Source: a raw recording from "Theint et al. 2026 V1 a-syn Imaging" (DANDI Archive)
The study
Lewy body dementias involve alpha-synuclein aggregates in cortical neurons and impaired visual perception. Thy1-jRGECO1a mice received alpha-synuclein pre-formed fibrils, which seed aggregates, or a control solution in primary visual cortex (V1), and were imaged awake through a cranial window over the following months. The authors ask how this pathology affects spontaneous and visually evoked neuronal activity.

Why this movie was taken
It is one of many recordings across mice, months and visual conditions. The mouse is awake and head-fixed before a black screen, with no visual stimulus, 3 months after injection; the file does not say which injection. Two-photon imaging shows upper layers of V1. jRGECO1a, a red calcium indicator, brightens in neurons and their processes when they fire; it does not report aggregates. Left: fluorescence. Right: same field, rise above baseline (dF/F against each pixel's 30th percentile, smoothed; black 0%, white +97%); faint flickering grain is photon noise. The clip covers 59.6 s in 150 frames, 0.4 s apart, each averaging 4 raw frames (10 Hz), cut from 3000 raw frames. Pixels are 1.1 µm. Frames are rigidly aligned, but motion in depth remains; bleaching is uncorrected. Contrast is fixed; the picture may be rotated or mirrored.

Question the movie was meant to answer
Without visual stimulation, which cells or processes change in calcium signal, when, how often, and how are these changes distributed in space and time?

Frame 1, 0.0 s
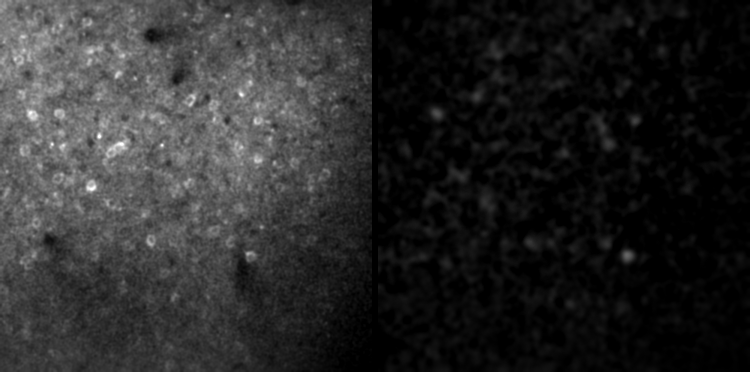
Upper-layer V1 is nearly quiet in this first frame, with only a few neurons modestly above baseline. The Thy1 promoter drives jRGECO1a mainly in excitatory pyramidal neurons (PMC6181368), whose cell bodies appear as rings because the indicator fills the cytoplasm and is largely kept out of the nucleus. Between them lies neuropil, the mesh of dendrites and axons whose pooled signal forms the diffuse glow. The dark, soft-edged gaps are probably blood vessels, which lack indicator or shadow the tissue below.

When a pyramidal neuron spikes, voltage-gated channels admit calcium and jRGECO1a brightens. In V1 of other Thy1-jRGECO1a mice the signal halves in about 0.1–0.2 s (PMC6181368), so a brief spike burst can come and go within one or two of these 0.4 s frames, and a longer transient implies continued spiking. With a black screen, drive should come from recurrent cortical input, thalamus and arousal or movement signals. The recording asks which cells fire, how often and whether together, the activity that alpha-synuclein aggregates might alter.

Here, the clearest rise sits on a ring-shaped cell beside a vessel shadow, with weaker ones on two other somata, far apart. Several of the brightest resting cells show no rise, so their brightness probably reflects expression or resting calcium rather than current firing. The neuropil shows no coordinated rise.

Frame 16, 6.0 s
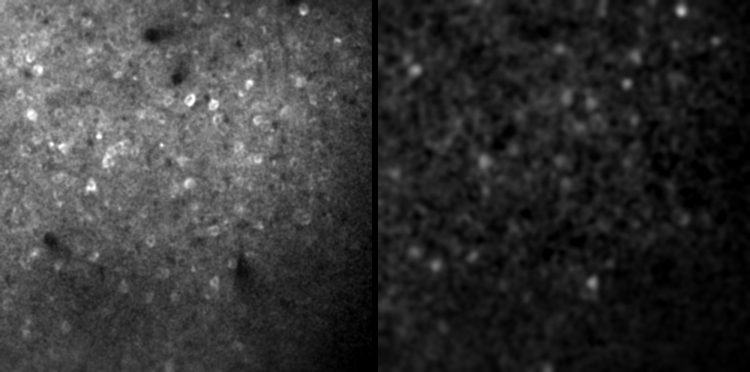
Activity in V1 stays sparse and changes membership from second to second. At about 2 s one neuron toward the dim flank nearly doubles its fluorescence, while a second, well separated cell stays raised from 1.2 to 2.0 s. Both are back near baseline by 2.8 s, as expected for brief spike bursts followed by calcium extrusion and indicator unbinding. The first cell was a faint ring beforehand, which favours real firing.

At 5.2 s a soma toward the lower vessel shadow and another near the upper edge flare almost as strongly, with a weaker rise in a neuron below the upper vessel shadows. The ring pattern changes abruptly across the whole field in that frame and stays changed, so the focal plane has probably shifted in depth. Some of these rises are therefore probably cells entering focus, although movement-linked input could also make them fire.

At 6.0 s a dozen or so dispersed somata are modestly elevated, with a faint lift in the neuropil, which could be a weak shared drive such as arousal or movement.

The same caution applies to my first note: the cell beside the vessel disappears and returns, so its rise may be motion in depth rather than firing.

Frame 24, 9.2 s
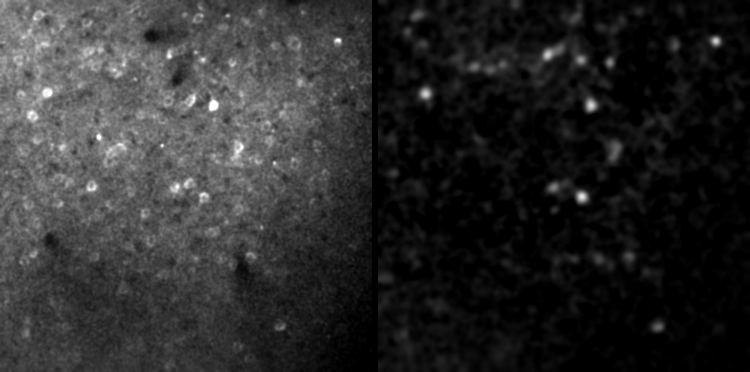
V1 passes through a busier spell, with a dozen or so neurons rising in quick succession rather than as one synchronous group. A cell at the tissue edge flares at 7.2 s, scattered somata follow at 7.6 s, and by 8.0 s a mostly different set is up, including one beside a vessel shadow and a short chain of signal that could be a soma with its dendrite or adjoining cells. The neuropil stays mildly raised until about 7.6 s and falls to its lowest by 9.2 s, which modestly supports the weak shared drive suggested earlier, perhaps arousal or movement.

One bright neuron in the central pair is up at 7.2–7.6 s, falls at 8.0 s and rises again by 9.2 s while staying in place, so repeated bursting is likely. A small, compact profile at the far flank stays raised from 6.4 s. Many other ring-shaped cells appear or vanish within 0.4–0.8 s, so depth motion still inflates the apparent turnover.

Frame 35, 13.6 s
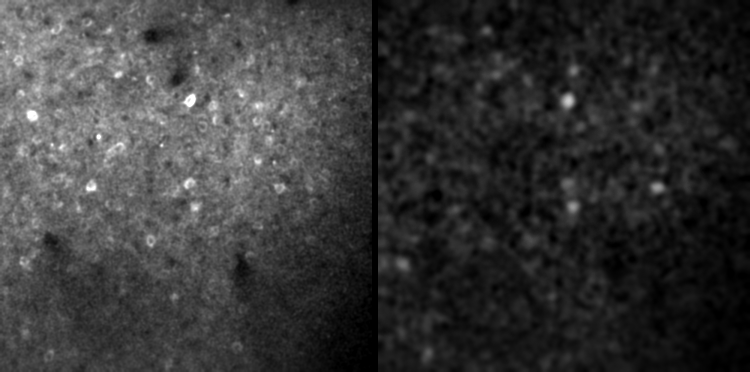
V1 drops into a brief lull and then recruits a different set of neurons, while the neuropil rises again. At 10.0 s one soma flares alone, and by 10.8 s only a few scattered cells are up against very low neuropil. An edge cell then fires strongly at 11.2 s and stays up to 12.0 s, and a lower central cell stays up through 10.8–11.2 s before fading.

In the pair just below the upper vessel shadows, the neuron I flagged for repeated bursting has decayed and fires again at 12.8 s, returning near baseline by 13.6 s. Its neighbour is up from 12.0 to 13.6 s and strongest at 13.2 s. Its ring brightens in place, and the indicator decays well within that time, so it probably keeps spiking for more than a second. Their overlap may reflect shared input, but one coincidence cannot show coupling.

The neuropil climbs gradually from 11.2 s, consistent with renewed diffuse input, though focus drift could contribute. A flank cell raised until 12.0 s then loses its whole outline, suggesting it left focus. Another flank cell is very bright at 13.6 s without a matching dF/F rise, so its baseline is probably already high.

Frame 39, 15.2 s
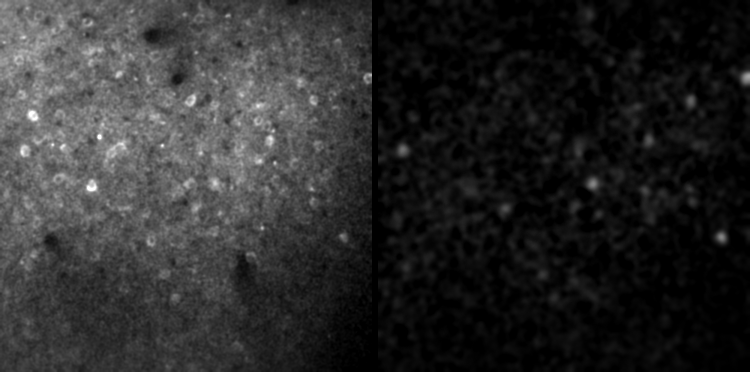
Two well-separated V1 neurons fire strongly together at 14.8 s, one at the far flank and one in the lower centre of the field, while the neuropil is still raised. The flank neuron was a clear ring beforehand; both brighten sharply in place and have largely decayed by 15.2 s, as expected for short spike bursts. Shared input could explain the coincidence, but at 0.4 s per frame one joint event may be chance.

Activity before this is weaker and handed from cell to cell: the neuron below the upper vessel shadows that was up from 12.0 s fades after 13.6 s and rises weakly again at 14.8 s, and a lower central cell stays up until 14.0 s. A broader patch, probably several adjoining cells or processes, is raised from 14.0 to 14.8 s, peaking at 14.4 s.

By 15.2 s the neuropil has dropped across the field. Diffuse input has probably ended, since this indicator can decay within one frame, though slight depth motion may contribute. An edge cell stays raised and a dim-flank cell newly appears.

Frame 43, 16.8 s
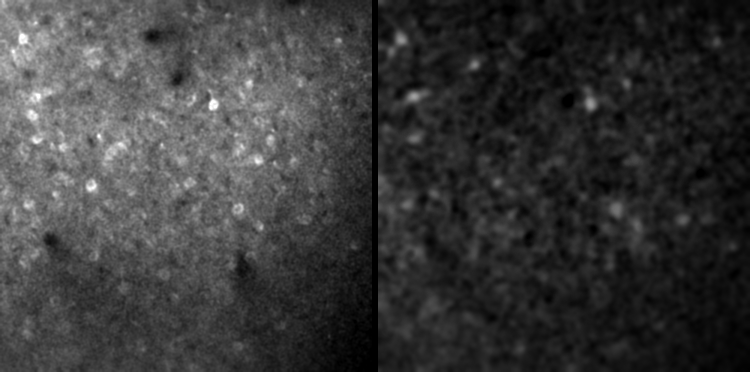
V1 fires sparsely again, falls nearly silent, and is then probably jolted by brain movement at 16.8 s. At 15.6 s one central neuron brightens as its neighbour fades, and a soma toward the dim flank flares. Both are near baseline by 16.0 s, consistent with brief spike bursts, although the second cell's ring appears only in that frame and may simply have crossed the focal plane. A cell beneath a vessel shadow rises at 16.0 s and weakens by 16.4 s, when the neuropil reaches its lowest level in this interval.

Within 0.4 s signal then lifts across almost the whole field. Many ring profiles are replaced, the tiny bright puncta fade, and a bright ring below the upper vessels vanishes, leaving a spot below baseline beside a newly bright soma. Firing alone would not swap outlines this way, so depth motion explains much of the lift and many apparent new cells. The mouse probably moved; movement-linked arousal could add real neuropil input, but this frame cannot separate the two.

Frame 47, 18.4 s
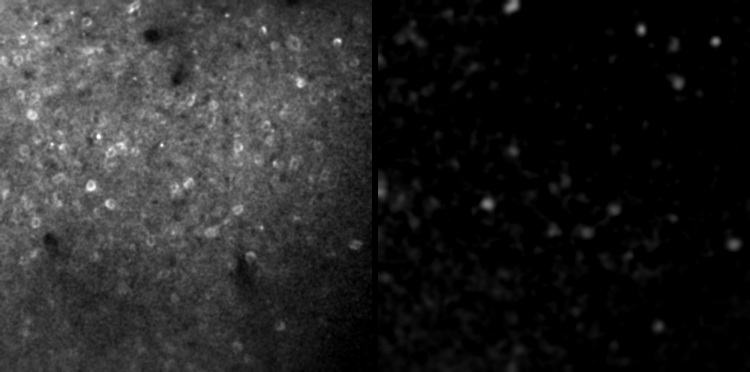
A local group of V1 neurons lights up at 17.2 s, the clearest clustered event so far. Two neurons near the edge, tens of micrometres apart, rise strongly, and a third farther along the same flank rises less. All three were slightly up at 16.8 s, peak in place and have mostly decayed by 17.6 s. They appear just after the tissue shift at 16.8 s, so entry into focus probably contributes. Yet the plane stays displaced through 18.4 s while their signals fall, and a bright cell between the two strong ones shows no clear rise, so real spiking and calcium clearance probably contribute too. Shared local input or movement-linked arousal could have recruited them.

Activity then disperses. A cell beside the lower vessel shadow rises at 17.6 s, stays up through 18.0 s and is gone by 18.4 s, when other scattered cells are up, including one at the upper edge.

The neuropil stays mildly raised through 18.0 s, then collapses across most of the field within 0.4 s. The displaced plane has not yet returned, so ending diffuse input is a more likely cause than another depth shift.

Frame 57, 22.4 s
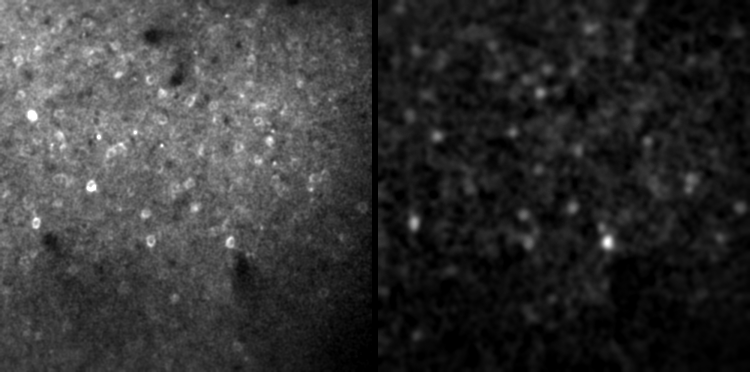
One V1 neuron fires strongly at 20.0–20.4 s and tapered processes on opposite sides of it light up with it, probably its proximal dendrites. In other pyramidal neurons, backpropagating spikes open calcium channels along dendrites, so a burst can fill soma and dendrite together. Its soma was not visible at 19.6 s and the rings around it hold steady, so firing rather than focus probably reveals it. The event is gone by 21.2 s, and the same site is weakly up again at 22.4 s. A distant cell near the edge also rises at 20.4 s, too slight a coincidence to show coupling.

Two other neurons stay raised in place through 21.2–21.6 s, consistent with repeated spikes. At 22.4 s a soma beside the lower vessel shadow flares and an edge cell rises with it. The first has no clear ring at 21.6 s, so it may partly have entered focus.

The neuropil rises, dips at 19.6 s, then stays mildly up and is widespread at 22.4 s. Diffuse input is possible, though some rings still come and go with slow focus drift.

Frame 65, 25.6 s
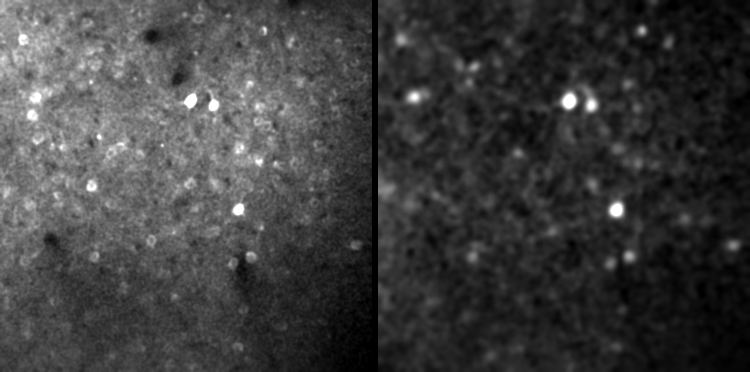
V1 goes from near silence to its strongest firing so far. By 22.8 s the flare beside the lower vessel shadow and the neuropil have both fallen. At 23.2 s the focal plane shifts abruptly and a soma above the lower vessel shadow flares, then fades as the plane settles by 24.0 s. At 24.4 s a separate soma beside that shadow fires and partly decays by 25.2 s, while cells at the upper edge and brighter flank are also up.

The neuron below the upper vessel shadows, which fired at 12.0–13.6 s, rises modestly at 24.4 s with the plane steady, is intensely bright at 25.2 s and stays so at 25.6 s, probably through sustained bursting. Thin processes radiate from it at 25.2 s, probably proximal dendrites loaded by backpropagating spikes. At 25.6 s its close neighbour brightens with a curved process, as do the soma that flared at 23.2 s and an edge neuron of the 17.2 s group.

These three join just as the plane shifts again, and each also appeared around an earlier shift, so entry into focus probably explains part of their rise; the first neuron's rise began before it. Movement-linked input could add to both their firing and the raised neuropil, but timing alone cannot separate them.

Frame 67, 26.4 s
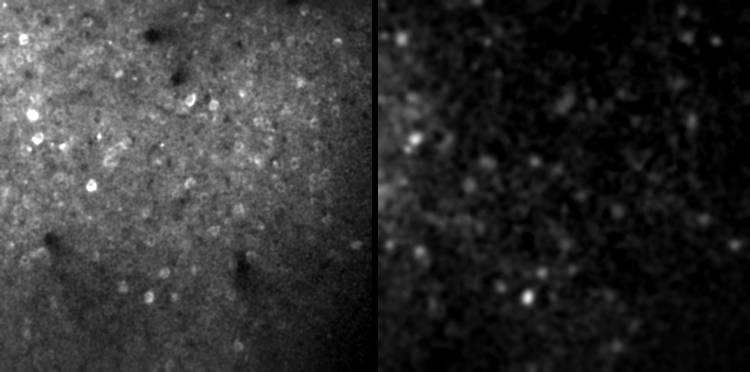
The strong burst in V1 ends within 0.8 s. By 26.0 s the close pair below the upper vessel shadows has lost most of its rise, along with the curved process, while the more distant soma decays more slowly. By 26.4 s all three are near baseline, although the plane is still displaced and the pair's rings remain visible in place. A focus change would not remove their signal this way, which supports real spiking followed by calcium clearance; the slower soma probably fired later or longer.

Activity passes to other cells. Two somata toward the dim flank rise at 26.0 s. One has largely faded by 26.4 s as a neighbour a few tens of micrometres away becomes the strongest signal. That neighbour had no clear ring earlier, so it may have entered focus.

The neuropil falls across most of the field at 26.4 s but stays raised along the brighter edge. Diffuse input has probably waned, but one edge soma loses its outline as another brightens, so depth motion contributes again.

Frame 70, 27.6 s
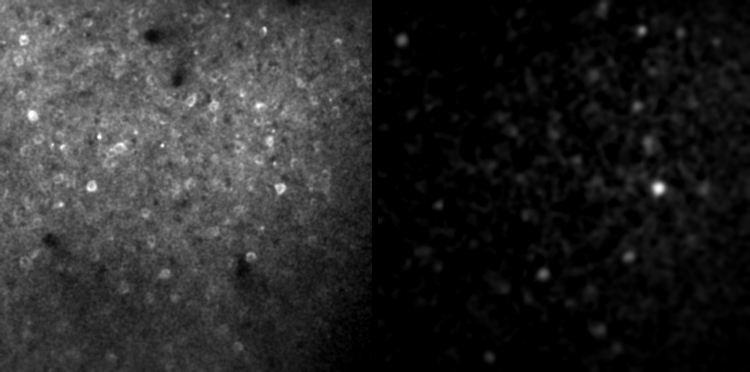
V1 falls nearly silent at 26.8 s and then recruits a new, scattered set of neurons. The soma that dominated the dim flank is much weaker by 26.8 s and its ring is gone by 27.2 s, and the raised edge soma vanishes within 0.4 s. Both therefore probably left the focal plane, which supports my earlier doubt about the dim-flank cell.

One neuron on the opposite flank rises very strongly at 27.2 s and stays high in place at 27.6 s, dimming only slightly. The indicator usually loses most of its signal within a frame, so this neuron probably kept spiking. It showed no clear ring at 26.8 s, so entry into focus may add to the rise. A distant soma near the upper edge flares with it but decays faster, probably after fewer spikes. By 27.6 s, a cell beside the lower vessel shadow is weakly up.

The neuropil lifts broadly at 27.2 s, then falls at 27.6 s while staying faintly raised around the strong neuron's flank. Brief shared input is possible, but the ring turnover suggests that tissue motion shapes this uneven pattern.

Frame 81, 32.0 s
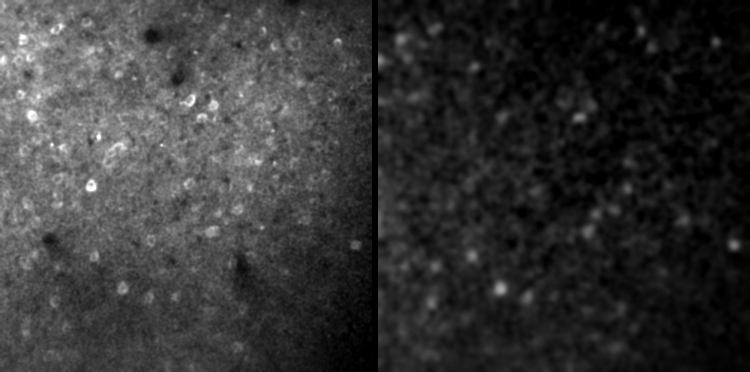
Two V1 neurons give the clearest events. At 28.8 s the neuron that fired at 20.0–20.4 s fires again, and processes on both sides of its soma light up with it, probably proximal dendrites loaded by backpropagating spikes. It stands out only while active and has faded by 29.6 s. A small central group is up at 29.2 s; its brightest member vanishes by 29.6 s while a neighbour's ring persists.

A neuron on the brighter flank then rises modestly at 29.6 s, strongly at 30.0 s, and at 30.4 s is so bright that its ring looks filled. Its ring was already visible at 29.2 s, which favours a real spike burst. The persistently bright cell nearby rises modestly with it. By 31.2 s its outline is lost, so a change of focus may have hidden the end of its decay.

The neuropil nearly empties at 31.2 s. At 31.6 s the focal plane shifts abruptly and several separated somata flare, including the soma above the lower vessel shadow that flared at 23.2 and 25.6 s and an edge cell of the 17.2 s group. Their recurrence at shifts suggests entry into focus, though movement could also recruit the same cells. By 32.0 s the neuropil lift is strongest along the brighter flank and several dim-flank rings appear.

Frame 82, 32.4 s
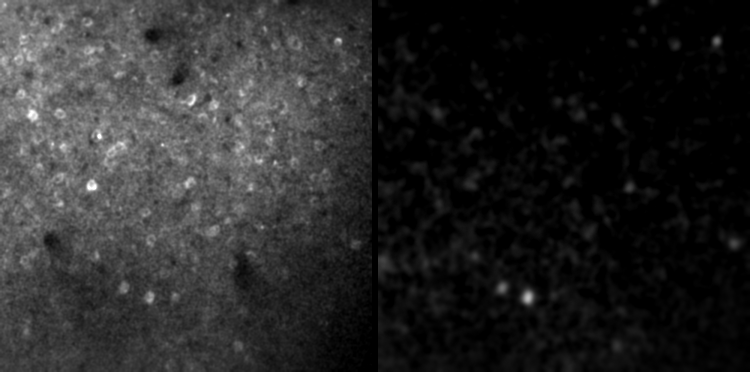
Signal on V1's dim flank passes from one neuron to its neighbour while the rest of the field quietens. The soma that was strongest at 32.0 s has lost part of its rise, and a cell a few tens of micrometres away, only modestly up before, now gives the strongest signal. The same two cells lit up in the same order at 26.0–26.4 s. Both handovers come within a second of an abrupt tissue shift, at 25.6 and 31.6 s, so the tissue relaxing back through the focal plane could reveal first one cell and then the other. Movement-linked input recruiting them in sequence is the alternative, and the movie cannot decide between them. The handover is not evidence that one cell drove the other.

The neuropil drops across nearly the whole field within 0.4 s, a fall that this indicator can follow, so diffuse input has probably waned. Several rings along the bright edge and dim flank also fade or vanish as others appear while the plane relaxes. A distant, compact profile near the upper edge stays weakly raised in place.

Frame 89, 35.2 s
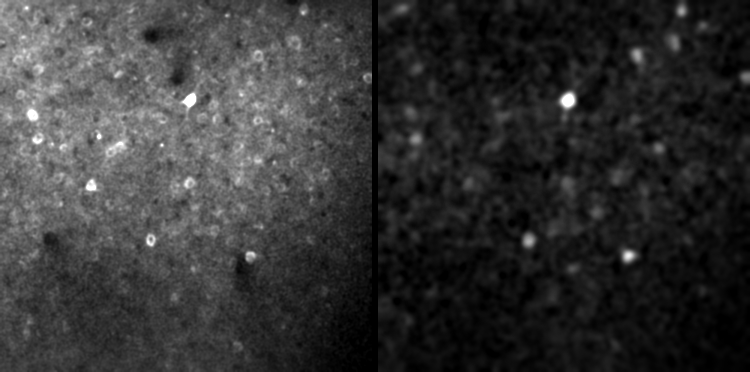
V1 passes through a lull and a scattered bout, then builds to another strong burst in the neuron below the upper vessel shadows that fired at 25.2 s. Its ring is visible throughout, rises modestly at 34.8 s and looks filled at 35.2 s, with a short process beneath it that is probably a dendrite. This in-place rise strongly favours renewed spiking.

At 34.0 s a neuron low in the field fires strongly: its ring is clear at 33.6 s, fills at 34.0 s and is faint again by 34.4 s. A nearby lower central neuron is up at 33.6 s, close to baseline at 34.4 s and up again at 34.8–35.2 s with its ring persisting, so two separate bursts are likely. The dim-flank cell from 32.4 s instead fades gradually, nearing baseline by 34.4 s, as the tissue relaxes from its shift; loss of focus or a few late spikes could both explain this.

By 35.2 s the neuropil has lifted broadly without an abrupt plane shift, which favours shared input. The soma beside the lower vessel shadow and several rings toward the upper edge appear with it and may be part of the same recruitment.

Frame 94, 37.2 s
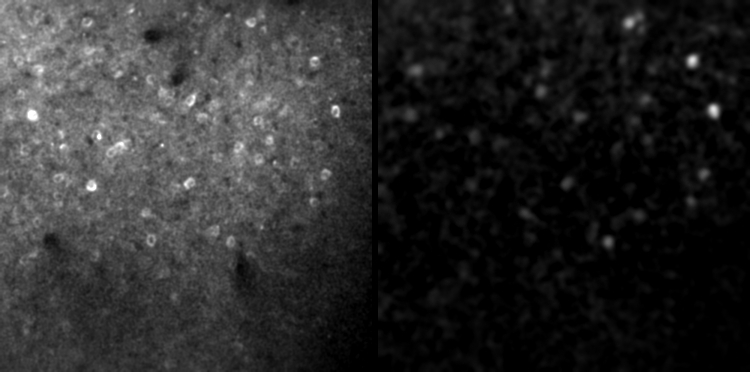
V1's strongest activity stays with the neuron below the upper vessel shadows, which bursts again after a brief pause. Its signal drops sharply at 35.6 s, returns to an intense, filled profile at 36.0–36.4 s, then falls close to baseline by 37.2 s with its ring still in place. The rings elsewhere hold steady through the dip, so a pause in spiking followed by a second burst fits best. A weaker rise alongside it at 36.0 s could be a neighbouring cell or a process.

Other neurons fire around it. At 35.6 s, during the pause, a soma toward the upper edge flares and an edge cell rises with it. At 36.8 s another soma just beyond the bursting neuron flares and has nearly gone by 37.2 s, and two dim-flank cells become prominent at 36.8–37.2 s. None of these last three had a clear ring at 36.4 s, so entry into focus may explain part of their rise.

The neuropil is much lower from 36.0 s, so the strong rebound did not need a field-wide rise in input. The soma beside the lower vessel shadow fades after its single bright frame, consistent with a short burst.

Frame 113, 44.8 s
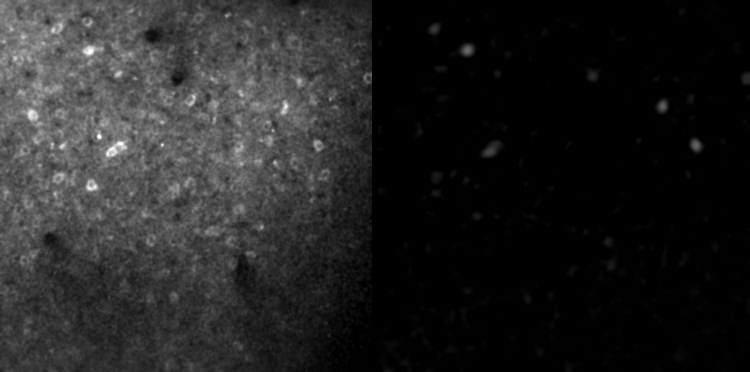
V1 keeps firing through changing sets of neurons, mostly one or two strong cells at a time. At 37.6 s a lower central soma and another toward the brighter flank flare for a single frame. A neuron beside the upper vessel shadows is strong at 38.0–38.4 s, and two far-apart cells, one at the upper edge and one low in the field, are up at 41.2 s. At 42.8 s a more central neuron peaks with a small group of upper cells; it was already up at 42.4 s and fades by 43.6 s without losing its ring, favouring real spiking.

The neuron below the upper vessel shadows fires again at 39.6 s, more modestly than before, and is near baseline by 40.4 s with its ring in place, so this active cell has fired repeatedly within about 15 s. At 44.8 s both members of a touching central pair brighten slightly in place, too little to show shared input.

Other rises are less secure. The two dim-flank cells of 37.2 s lose their outlines by 38.4 s, supporting my suspicion about focus. The soma beside the lower vessel shadow flickers up at 40.0 and 43.6 s. The neuropil rises briefly around 38.4, 40.4 and 42.8 s and is lowest at 39.2 and 44.8 s, so diffuse input probably comes and goes within seconds.

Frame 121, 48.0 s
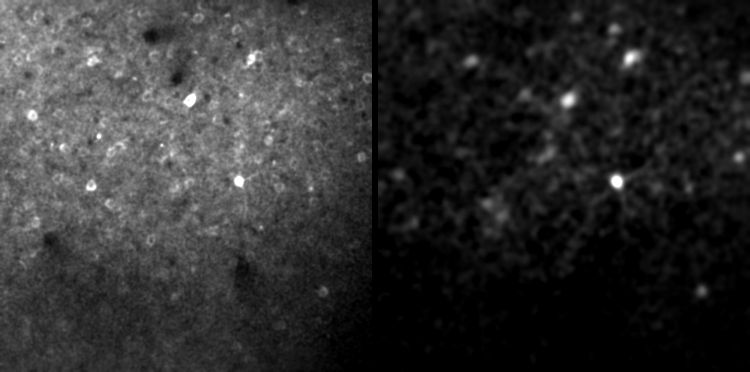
V1 falls almost silent, then recruits several neurons into a strong, widely spaced burst at 48.0 s. At 45.2 s the central pair drops to baseline and the whole field dims by roughly 10% at once, with ring outlines in place. A focal-plane change would replace outlines, so waning diffuse input or a brief optical change fits better.

By 46.0 s the neuropil has lifted and a lower central neuron fires. Its ring persists as it fades by 46.4 s, favouring real spiking. Weaker cells follow at 46.4 s, and the neuropil falls again by 46.8 s.

At 48.0 s the same neuron below the upper vessel shadows bursts again in place. A flank soma already weakly up at 47.6 s rises strongly with it. The strongest signal comes from a more central soma with thin radiating processes, probably calcium-loaded dendrites. It had no clear ring just before, but the rings elsewhere show no abrupt shift, so firing rather than entry into focus probably reveals it. Renewed neuropil signal fits shared input to these separated cells, though motion could also lift it.

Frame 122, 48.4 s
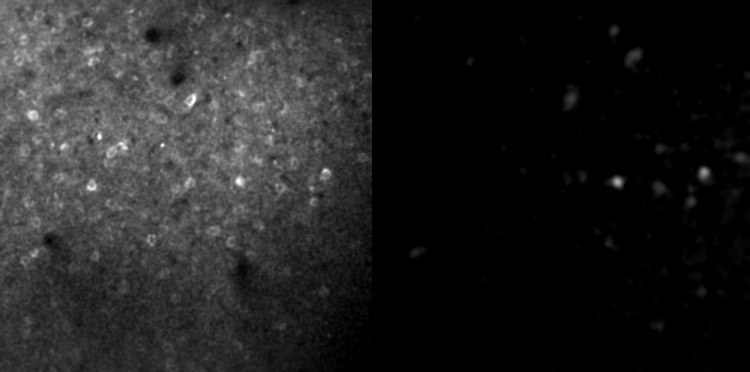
The widely spaced burst in V1 collapses within 0.4 s. The neuron below the upper vessel shadows falls to a weak rise and looks like a hollow ring again in the same place, which supports real spiking followed by calcium clearance. The flank soma that fired with it fades similarly. The central soma drops but remains clearly raised, and its radiating processes are no longer visible. Thin dendrites often clear calcium faster than somata because of their high surface-to-volume ratio, but a small depth shift could also hide them.

The neuropil darkens across most of the field. In V1 of other Thy1-jRGECO1a mice the signal halves in about 0.1–0.2 s (PMC6181368), so a fall this abrupt is compatible with shared input simply ending, and the overall ring pattern shows no large shift. A soma roughly 100 µm beyond the central one, toward the edge, becomes one of the two strongest signals, within the only patch of neuropil still faintly raised. It lies where a neuron fired at about 2 s. It had no clear ring at 48.0 s, so it may have fired, entered focus, or both.

